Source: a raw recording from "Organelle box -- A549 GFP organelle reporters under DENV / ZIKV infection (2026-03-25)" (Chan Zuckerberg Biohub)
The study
Live A549 human lung adenocarcinoma cells, each well carrying one GFP-tagged organelle marker, were imaged in 3D every 6 hours on a spinning-disk confocal, in two uninfected wells, a dengue-infected well and a Zika-infected well per marker. The collection pairs organelle reporters with label-free phase volumes over time.

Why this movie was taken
It is one of 9 fields of the dengue well C2 with this marker; fields of one well may overlap and are not independent replicates. Left: GFP-tagged H2BC21, marking chromatin, as a maximum projection that may not span the cells' whole depth (gamma 0.7; the brightest parts can saturate). Right: label-free phase of the same field, one plane, reconstructed from brightfield. 0.353 µm per pixel. Four frames, at 0, 6, 12 and 18 h after the first; filming began a few hours after virus was added, exact delay and dose not given. No channel reports which cells are infected. Cells can move, divide or detach unseen between frames. Bleaching, drift and focus are uncorrected. The field was not chosen for what it shows and may be uneventful.

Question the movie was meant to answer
Do chromatin appearance, nuclear shape, cell number or cell morphology change over 18 h in a dengue-exposed well, and if so, how does this compare with uninfected and Zika wells?

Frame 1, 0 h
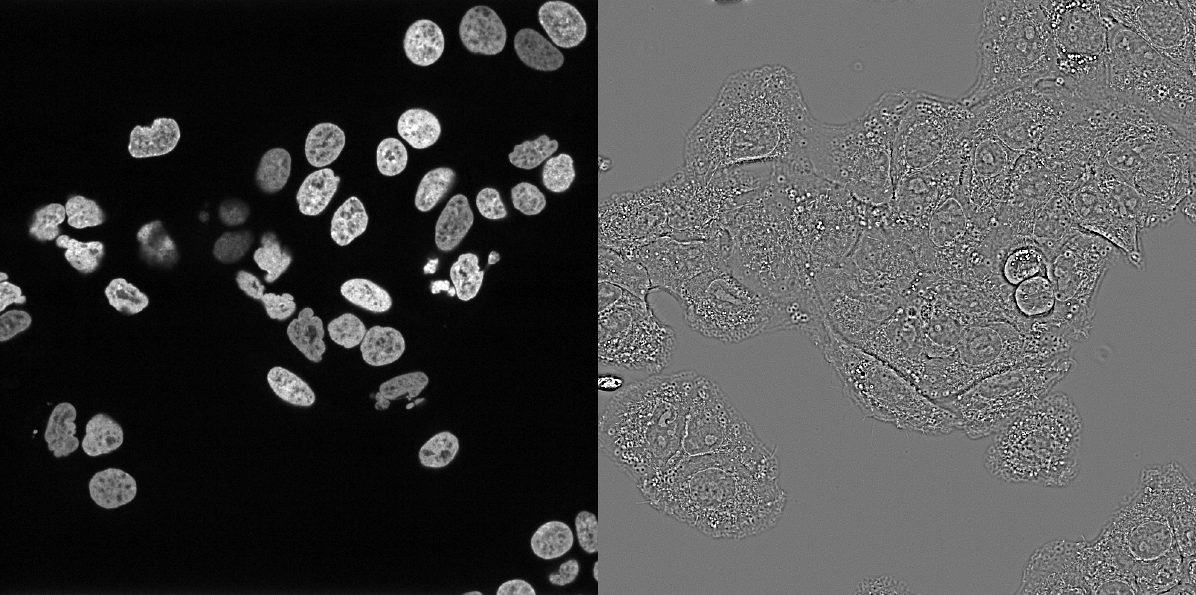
These A549 cells, a lung adenocarcinoma line, grow as spread epithelial islands with bare substrate between them. H2BC21-GFP is a core histone built into nucleosomes, so it reports how DNA is packed: interphase chromatin fills the nucleus around darker nucleoli, where histone is sparse, and it compacts in mitosis or apoptosis. Dengue, an RNA virus, replicates on ER membranes in the cytoplasm, yet part of its capsid protein enters the nucleus; in liver cells it binds core histones, H2B included [PMC3164731]. Any effect on chromatin could therefore be direct, or follow from stress, altered cell cycle or death. Which cells are infected is unknown.

Most cells are in interphase, with oval, textured nuclei and flat, granular cytoplasm joined to neighbours. Many nuclei, however, are notched or lobed, and a few have small chromatin bodies beside them, suggesting micronuclei or fragments. Indented nuclei are no commoner here than in uninfected fields filmed at the same time, so mis-segregation and nuclear deformation in this aneuploid line can explain them. Dim nuclei may express less reporter, and the blurred ones may lie partly outside the projected depth.

Each of two adjoining rounded cells holds one small, very bright chromatin clump, as expected of daughters finishing division. The clumps' irregular form keeps apoptosis possible.

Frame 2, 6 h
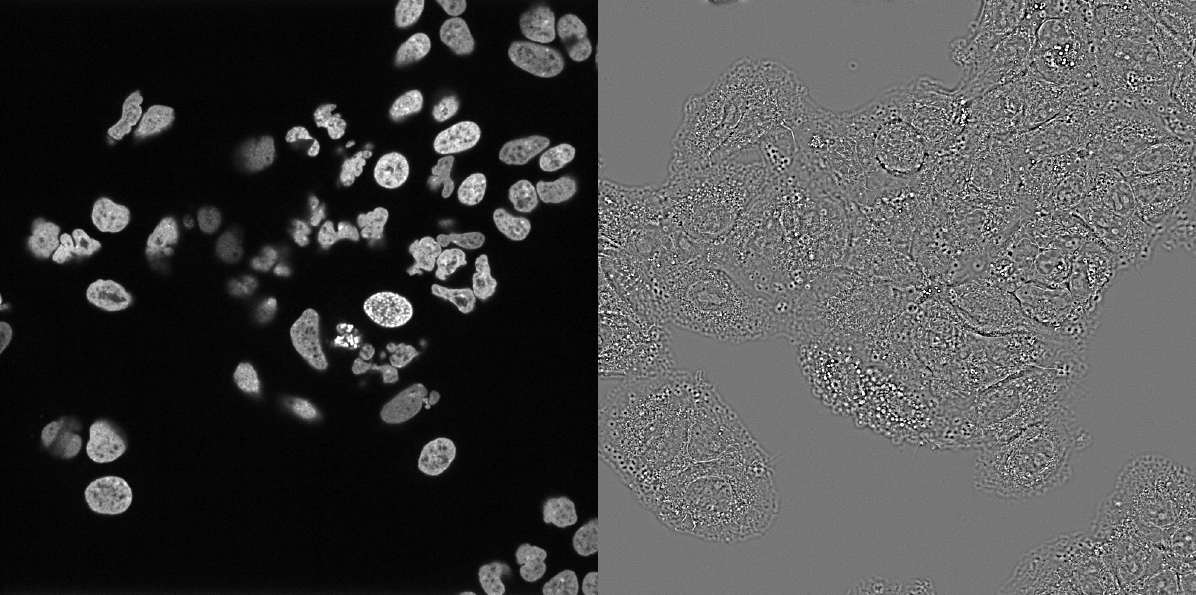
The island has remodelled its nuclei far more than its outline. Through its centre, smooth oval nuclei have given way to lobed, dumbbell-shaped or multi-part ones, often in close groups, and more chromatin bodies are present. Among sharply focused nuclei, roughly half now have an indented outline, against about a third at the start. Six hours is long enough for mitosis, so some are probably daughters whose envelopes closed around mis-segregated chromosomes; deformation of interphase nuclei or migration could also contribute. In the upper island a rounded cell contains chromatin bent into two lobes joined by a narrow bridge.

The rounded pair has gone, and flat cells with irregular, decondensed nuclei occupy its place. This favours division over apoptosis, although unseen detachment remains possible.

One large oval nucleus now has coarse, bright chromatin granules, probably prophase condensation. Beside it, a cluster of very bright globules has replaced an oval nucleus. Its cell is flat, not a rounded corpse, so scattered condensed chromosomes of an abnormal mitosis, condensed micronuclei and apoptotic fragments all remain possible.

At the lower margin two nuclei now lie where one did, probably after division, and refractile vesicles, possibly lipid droplets or vacuoles, crowd around both. Focus has shifted here and in every well checked, which exaggerates granules, so neither stress nor infection can be inferred.

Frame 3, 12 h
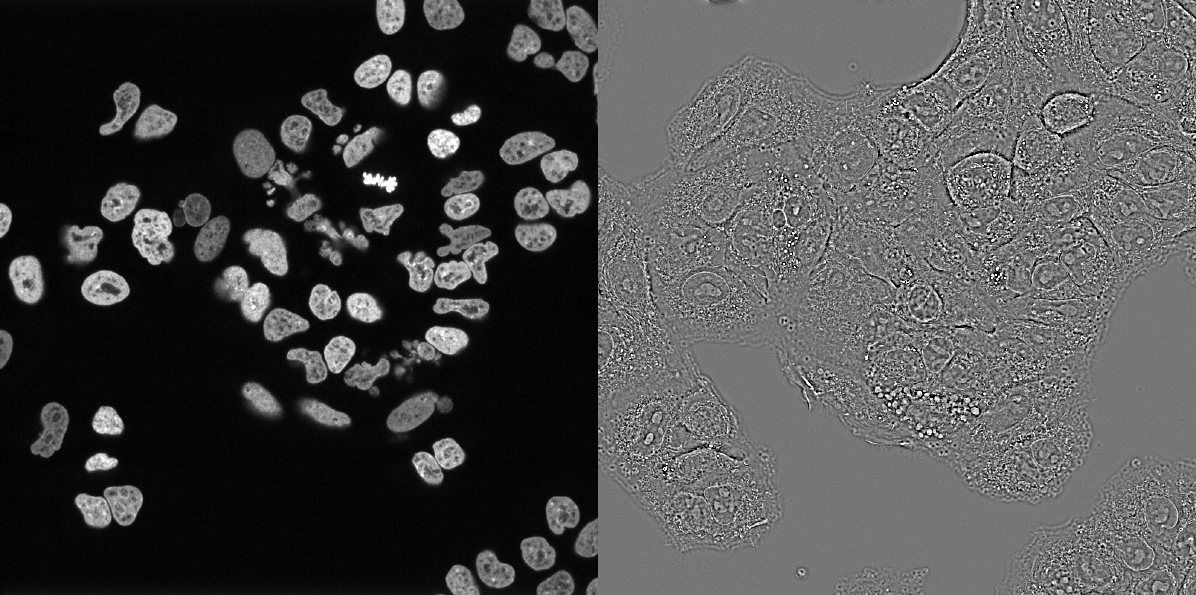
The island is still cycling despite its many abnormal nuclei. In its upper half a rounded cell holds an edge-on metaphase plate about 14 µm long, its chromosomes far brighter than any interphase chromatin. A second rounded cell nearby contains a small, bright, compact nucleus, with another bright nucleus beside it, probably daughters just leaving mitosis. Where the granular nucleus lay, two smaller, smooth nuclei now sit side by side, probably its daughters, which supports prophase. Close pairs have also replaced single nuclei near the lower margin and twice in the lower-left lobe, as expected after division, though the 6 h gap hides the mitoses. Some formerly blurred nuclei are now sharp, so counts alone would overstate growth.

The brilliant globule cluster has gone, and nuclei with open chromatin occupy its surroundings; mitotic exit or decondensation could explain this, as could clearance or detachment. Lobed nuclei persist in the right-central group, and several clusters of small chromatin bodies remain or have appeared, suggesting tolerated mis-segregation rather than widespread death. Around the lower-margin pair, refractile droplets are about as numerous as before and the largest slightly bigger, but they now gather around only one of the two nuclei. Their persistence in sharper focus makes the accumulation real. Nothing here identifies a dengue-specific effect.

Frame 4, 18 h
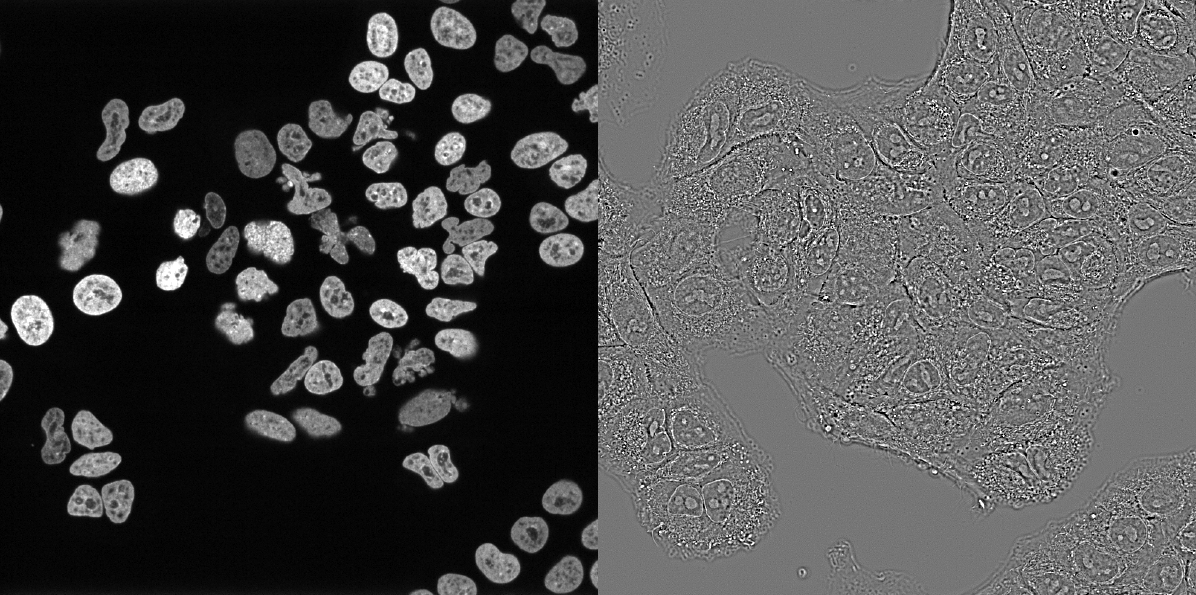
The island keeps dividing, and new daughters are rebuilding interphase nuclei. The metaphase cell has gone, and two separate nuclei lie either side of where its plate was, so it probably completed division; no cell now appears strongly rounded. The small, bright pair in the lower-left lobe has grown from about 93 and 61 to 142 and 129 µm² and become dimmer and more open, as expected when daughter nuclei import protein and decondense. The compact nucleus of the second rounded cell has likewise enlarged and dimmed as its cell flattened.

A bright, lobed nucleus on the left is replaced by two compact, brighter nuclei whose combined histone signal is close to the original's. They are probably recent daughters, suggesting that a misshapen nucleus need not block mitosis. Beside them a smooth, organelle-poor area has opened in the cell layer, perhaps a large vacuole or thin lamella. Nearby, a large nucleus looks finely granular but no more so than an average interphase nucleus, so it need not be entering mitosis.

Some scattered chromatin bodies near the centre have given way to connected, lobed nuclei with fewer satellites. Reassembly, movement or a different depth could explain this. Most of the large droplets have gone although both marginal nuclei remain, so consumption or release is likelier than cell displacement.

Abnormal nuclei persist without widespread death, and their share of the field has fallen back toward its starting level.

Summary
These A549 cells form an adherent epithelial island that kept cycling through 18 h. H2BC21-GFP, as nucleosomal histone, follows each cycle: open chromatin around nucleoli, condensation for mitosis, then reopening in daughters. At 0 h most nuclei were oval, but some were already lobed or had satellite bodies, and two rounded cells each held a small bright clump. By 6 h the pair had flattened or been replaced, and lobed, multi-part nuclei were common through the centre. A granular nucleus, probably in prophase, was replaced by two smooth ones at 12 h, when one rounded cell held a metaphase plate and another a compact, probably new daughter nucleus. By 18 h the plate had given way to probable daughters, and a bright lobed nucleus to two compact ones. Vesicles crowded one marginal region at 6 h, stayed about as numerous at 12 h around one of its two nuclei, then mostly disappeared. The island became more crowded with nuclei, mainly through division, probably, though migration and improved focus contribute. Widespread death was not seen.

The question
Partly. Chromatin and nuclear shape changed locally: indented outlines among sharp nuclei went from about a third at 0 h to half at 6 and 12 h and back to a third at 18 h. Condensation was cell-cycle-like, without a field-wide chromatin change. Separate large nuclear objects rose from 37 to 54; the isolated lower-left group went from three nuclei to five. Cells stayed spread and joined, apart from transient rounding (0, 6 and 12 h) and vesiculation (6 and 12 h).

Against other fields, little looks specific to dengue. Three uninfected fields and one Zika field also contained lobed nuclei, and mitotic figures appeared in both conditions. In whole-field counts, nuclear objects rose from 19 to 40 and 20 to 40 in two uninfected fields, 37 to 49 in the Zika field and 33 to 44 in a second dengue field. The 6 h rise in indented nuclei was not shared by that dengue field, so it is not a well-wide response. With few fields, overlapping nuclei, a focus shift at 6 h and no infection marker, a modest viral effect cannot be excluded.

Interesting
1. Lobed and multi-part nuclei appeared together in the central island by 6 h, and their share later fell. Faulty mitoses or envelope deformation could produce them, and reshaping or renewed division could remove them. The rise and fall are fairly certain in this field; the cause is not. Imaging every 5–10 minutes with lamin and tubulin markers, in infected and uninfected wells, would show which, and low-light controls would test phototoxicity.

2. Misshapen nuclei may still divide: a lobed nucleus at 12 h was replaced by two compact ones at 18 h with similar combined histone signal. Elsewhere, nuclear pairs stayed tightly apposed, notably at the lower margin from 12 to 18 h, possibly binucleate after failed cytokinesis. Confidence is moderate for division, low for binucleation. Lineage tracking with a membrane marker would test both.

3. Refractile vesicles rose and largely vanished within 18 h. They could be lipid droplets or vacuoles; in hepatocytes dengue stimulates droplet breakdown by autophagy [PMC3185800]. Vesicle-rich cells also occur in uninfected fields. The loss is clear, but identity and any viral link are guesses. A neutral-lipid dye and endpoint NS3 staining of the same cells would help.

